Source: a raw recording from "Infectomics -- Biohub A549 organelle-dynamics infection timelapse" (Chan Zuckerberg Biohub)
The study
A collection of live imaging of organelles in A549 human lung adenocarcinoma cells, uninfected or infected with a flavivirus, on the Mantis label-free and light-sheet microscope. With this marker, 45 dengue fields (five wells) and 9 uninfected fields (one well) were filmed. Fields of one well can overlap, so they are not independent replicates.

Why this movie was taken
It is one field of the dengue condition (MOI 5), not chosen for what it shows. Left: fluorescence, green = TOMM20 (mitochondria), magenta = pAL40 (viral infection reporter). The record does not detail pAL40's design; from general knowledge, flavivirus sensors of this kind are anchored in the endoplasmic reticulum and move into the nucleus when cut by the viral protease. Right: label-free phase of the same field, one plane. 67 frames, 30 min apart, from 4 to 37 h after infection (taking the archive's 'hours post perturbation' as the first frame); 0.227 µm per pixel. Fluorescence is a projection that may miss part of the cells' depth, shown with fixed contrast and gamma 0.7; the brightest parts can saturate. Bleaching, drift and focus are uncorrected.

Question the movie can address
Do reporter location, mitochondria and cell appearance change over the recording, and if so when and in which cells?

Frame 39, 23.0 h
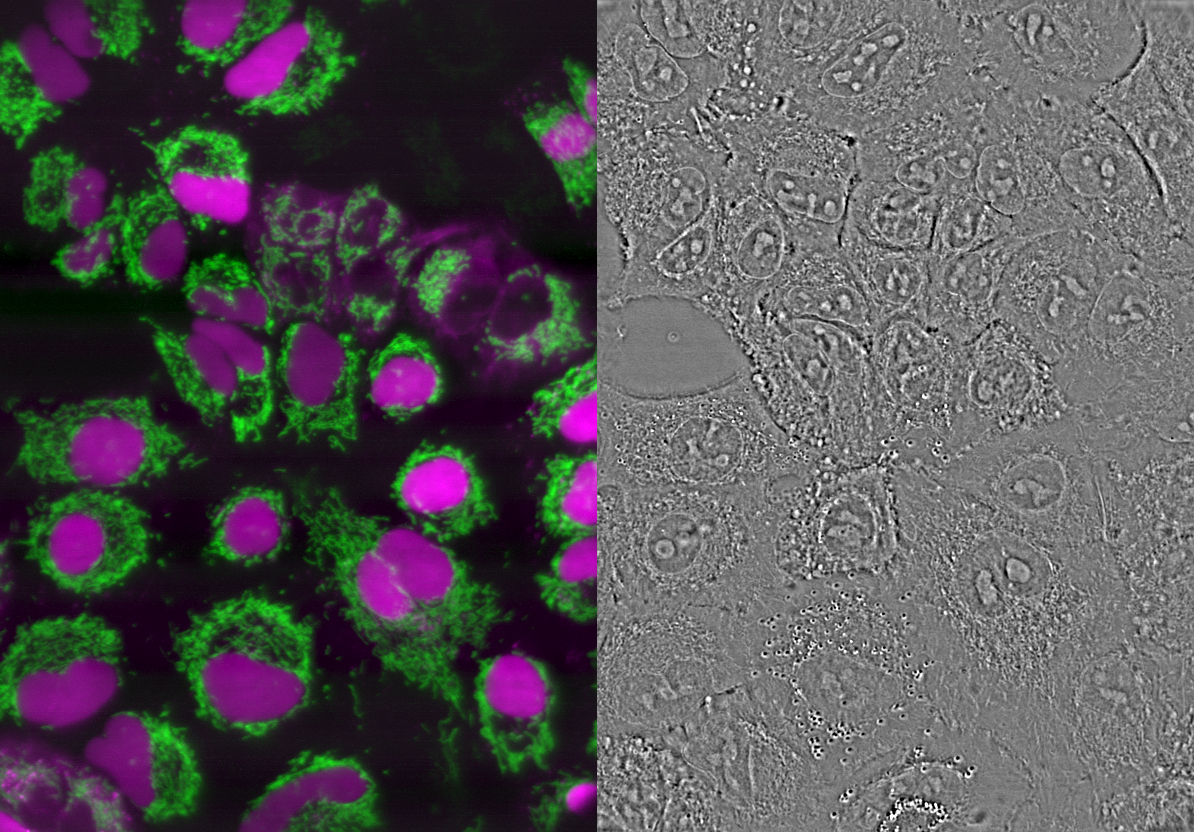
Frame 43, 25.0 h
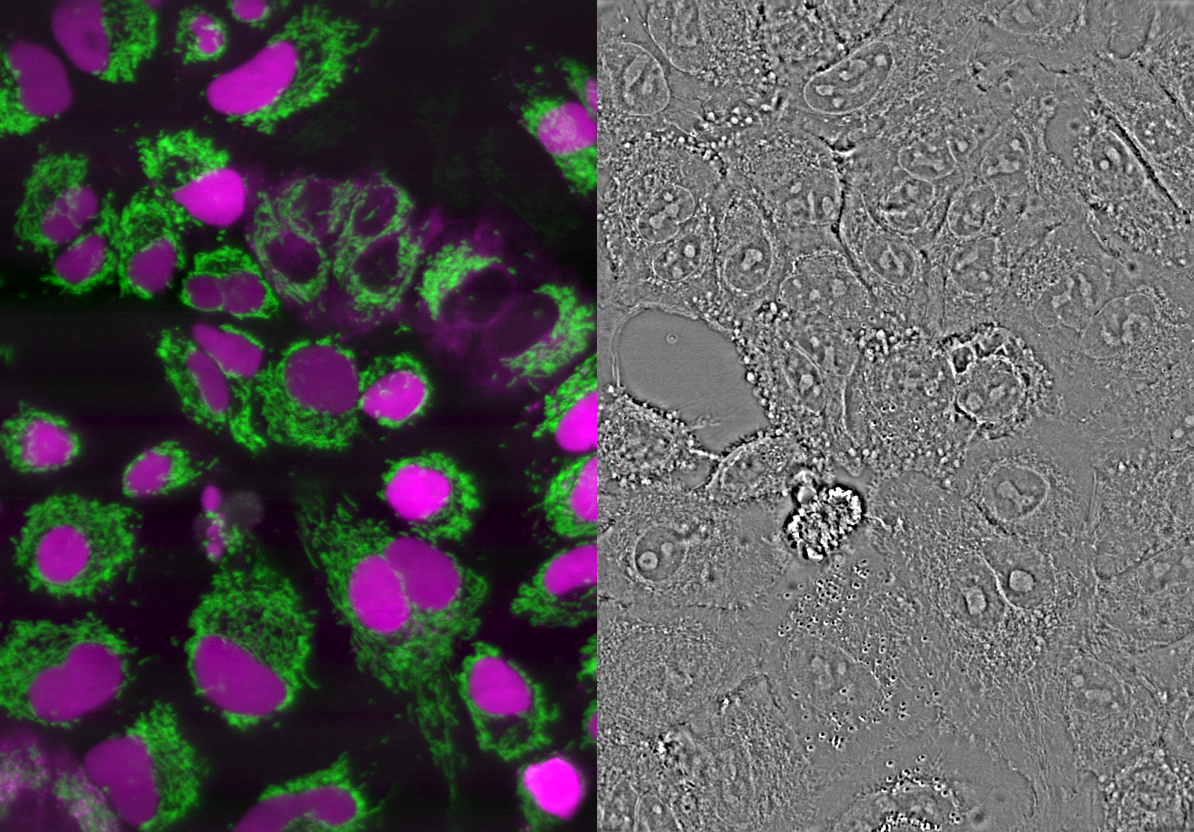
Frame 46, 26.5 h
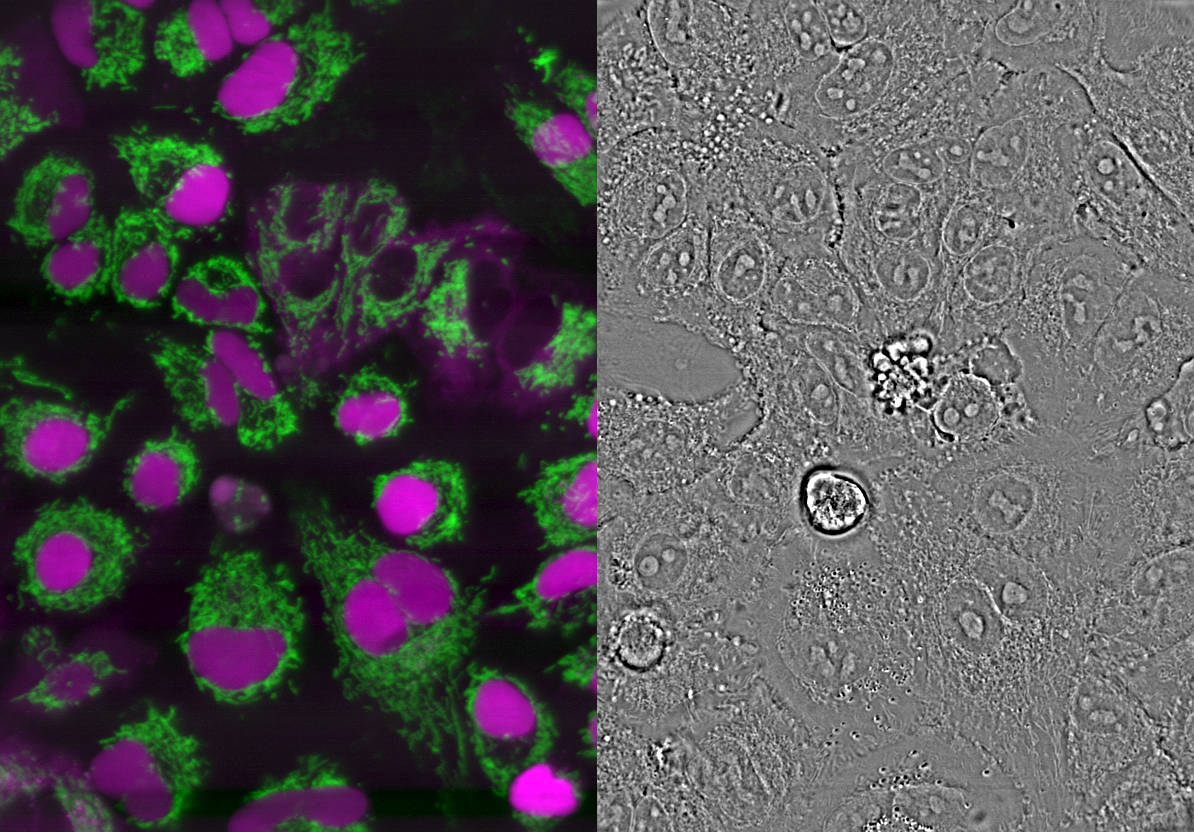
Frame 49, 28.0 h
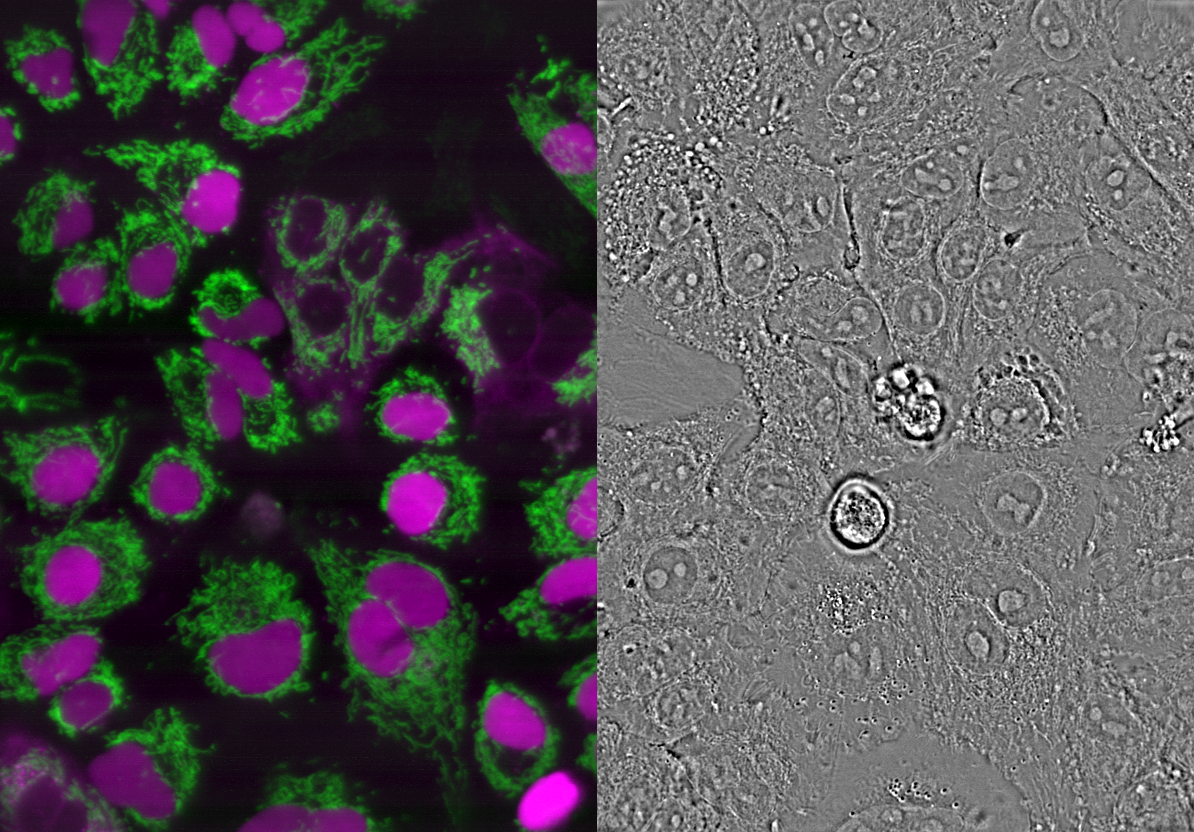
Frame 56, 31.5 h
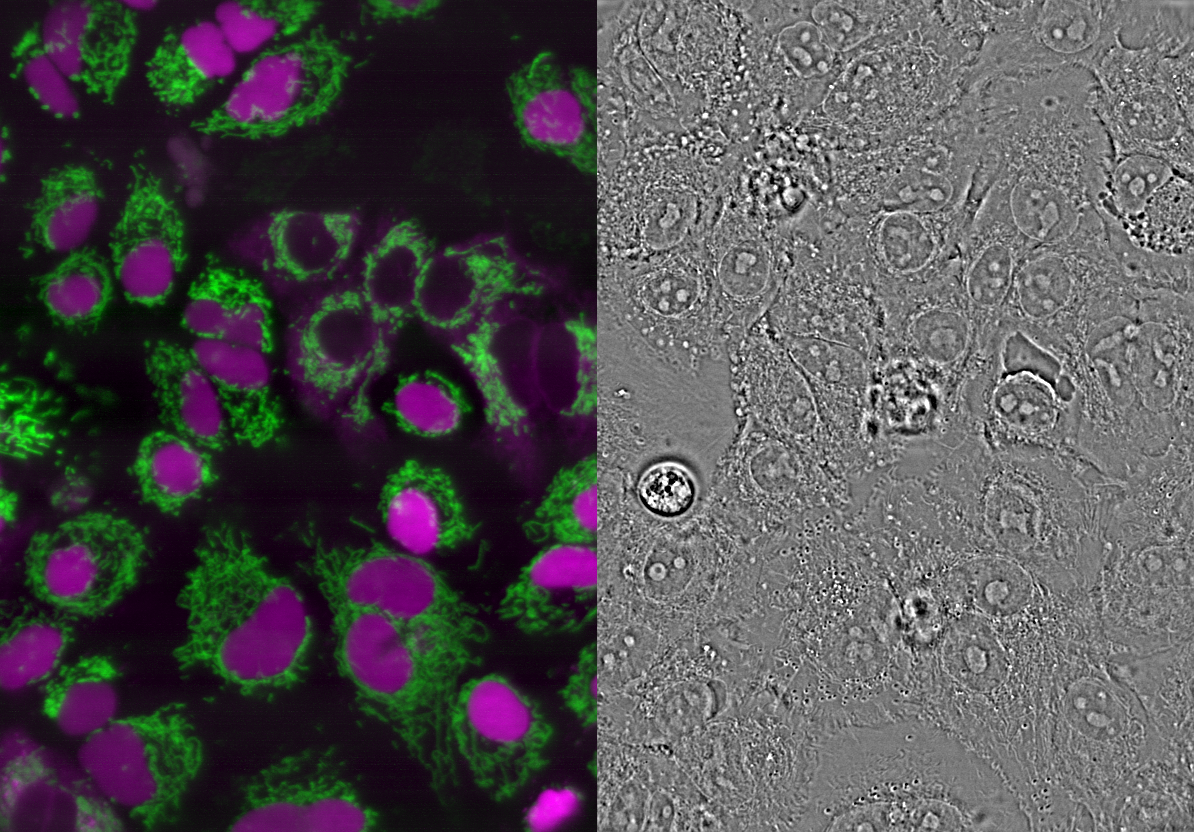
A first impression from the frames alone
Mitochondria enclose a cleared zone beside the nucleus in several activated cells. At about 21.5-25 h mitochondria loop around an emptier zone next to one reporter-filled nucleus. A compact ring sits in the indented nucleus of the upper gap-edge daughter at about 26-28.5 h, and from about 33 h a horseshoe of mitochondria surrounds a cleared zone beside a 13 h daughter's nucleus. Its repetition across lineages suggests a bulky juxtanuclear structure. In other work flaviviruses build perinuclear ER-derived membranes, but the Golgi and centrosome, or a vacuole, could occupy the same place.

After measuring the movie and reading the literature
A few infected cells ring mitochondria around a patch
In a few dengue-exposed lung cells whose infection sensor has switched on, mitochondria form a ring or horseshoe around a grainy patch beside a sometimes dented nucleus; this resembles the known flavivirus "factory", but the movies can neither show what the patch is nor establish that it is commoner than in uninfected cells.

The limits come first. The movies carry no ER, viral RNA, Golgi or centrosome marker, so what fills the zone is untested. A count shows the sign is uncommon at any one moment and not proven to depend on infection: clear zones beside about 4 of 71 reporter-positive nuclei at 20.5 h and 3 of 76 at 34.5 h, across four dengue wells, against 0 of 37 and 0 of 30 nuclei in two overlapping uninfected fields. The counts were unblinded and the excess is within chance.

The observation itself stands. In 3 of 3 named cells mitochondria arch around a patch beside the nucleus for hours. The cleanest, the upper gap-edge daughter, goes from an arch at 25 h to a closed ring at 26-28 h, sitting in a nuclear notch visible in phase, and refills by about 30 h. The 16 h daughter develops a crescent pocket and the 13 h daughter a horseshoe at 32.5-34.5 h; neither nucleus is dented. TOMM20 in the patches is about 20-26% of the surrounding wall and reporter is low. The texture is cytoplasmic, not that of a vacuole. The projection may miss depth, so a closed shell is not shown.

Clear cases exist in all three other dengue wells opened. In two B2 cells, chosen because they were striking, the zone began near 10.5-11.5 h with reporter puncta inside, then emptied as the nucleus folded around it, solidity falling from about 0.95 to 0.81-0.85. Uninfected mitochondrial masses contain small holes and one round hole of about 6 um, so absence in controls is not strict.

The favoured explanation, at even odds, is the flavivirus replication compartment. The nearest paper, PMC8699624, reports toroidal perinuclear compartments for Zika and DENV-2 with the centrosome and Golgi, and a bean-shaped nucleus for Zika; PMC10754076 reports perinuclear compartments for Zika and dengue. Against it, DENV-2 compartments matured at 48 h in the former and were not obvious in Vero cells, and WNV in A549 gathers mitochondria into the compartment rather than out of it. An ordinary centrosome/Golgi region, perhaps prominent after division, is a strong rival and may be the seed of the same structure.

What is left as new is small: a live mitochondrial ring that opens and closes in a few reporter-positive cells. No paper accompanies the record. A decisive test would stain dsRNA or NS3, ER lumen, Golgi and pericentrin, and score matched infected and uninfected post-mitotic cells blind.

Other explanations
Ordinary centrosome/Golgi area with mitochondria arranged around it: about 35%. For: same position; several cases follow a recent division (13 h and 16 h daughters, a B2 cell rounded at about 10 h); small reporter-containing holes occur in uninfected mitochondrial masses (other7 f18); low prevalence with no proven excess. Against: no deep notch or large persistent zone in 67 uninfected nucleus views. Not exclusive of the first.
Aggresome or autophagic/lysosomal cluster: about 10%. For: WNV and Zika compartments in A549 behave like aggresomes (PMC13288479); some dengue zones hold bright/dark granules. Against: with WNV at 30 h mitochondria colocalise rather than being excluded.
Vacuole: about 3%; textured interior, no refractile rim.
Projection or nucleus out of plane: about 2% for the three named cells. A projection can hide mitochondria only by missing part of the depth, so some zones may be tunnels or bowls rather than closed shells; the notch in phase makes a pure artefact unlikely for the upper cell only. Nuclei do explain 3 of 3 uninfected candidates flagged in the masked scoring.

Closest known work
Nearest: PMC8699624 (opened by passages). Zika, and DENV-2 at 48 h, in SNB19 astrocytoma: compact toroidal ER viroplasm beside the nucleus, associated with centrosome and Golgi; for Zika the nucleus is typically bean-like. Same: position, ring-like form, denting. Differs: fixed staining, other cell line, no mitochondrial statement in passages read.
PMC10754076 (opened): live Zika ER clusters merging into perinuclear compartments of 50-300 um2; DENV also. No mitochondrial result in passages read.
PMC13288479 (opened): A549; WNV and Zika compartments cluster asymmetrically in a vimentin cage; with WNV mitochondria condense and colocalise. Not dengue in passages read.
PMC5915449 (opened): Zika in Vero, mitochondria aggregate close to the factory; DENV-2 without obvious factory.
PMC13517270 (opened): Zika NS3 alone makes a similar structure with centrosome and Golgi.
PMC9640912 (opened): protease-released nuclear reporter; perinuclear ER signal rises with dengue reporter.
PMC10766649 (opened): SUN2 and cytoskeletal rearrangement in Zika infection.
Cortese 2017 was seen only as a reference; not opened.
LEFT AS NEW: a live mitochondrial ring that opens and closes in a few dengue-reporter-positive A549 cells.

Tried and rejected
Per-nucleus counts: went against a common or proven infection-specific sign; used to narrow the claim and lower the probability. Eight or so automatic picks were ER-bright or reporter-negative cells, or repeats of one cell, and were left out of the denominators. Mild nuclear concavity occurs in uninfected cells too (U1 and U33). Automated hole counting: dominated by gaps between cells; no conclusion. Masked tile scoring at frame 46: too little detail. At frame 48: only partly blind, since I had seen the fields and recognised the main ring; 3 flagged candidates were uninfected, and all 3 lay over nuclei; several of the dengue ones were weak. No rate drawn. Nuclear solidity cannot be measured automatically in uninfected cells; B2 values before about frame 14 and the upper B4 cell after frame 57 are unusable. A round mitochondria-lined hole about 6 um wide in an uninfected cell (other7 f18) shows the sign is not strictly absent in controls. Reporter-negative cells within dengue fields were not counted as an internal control.

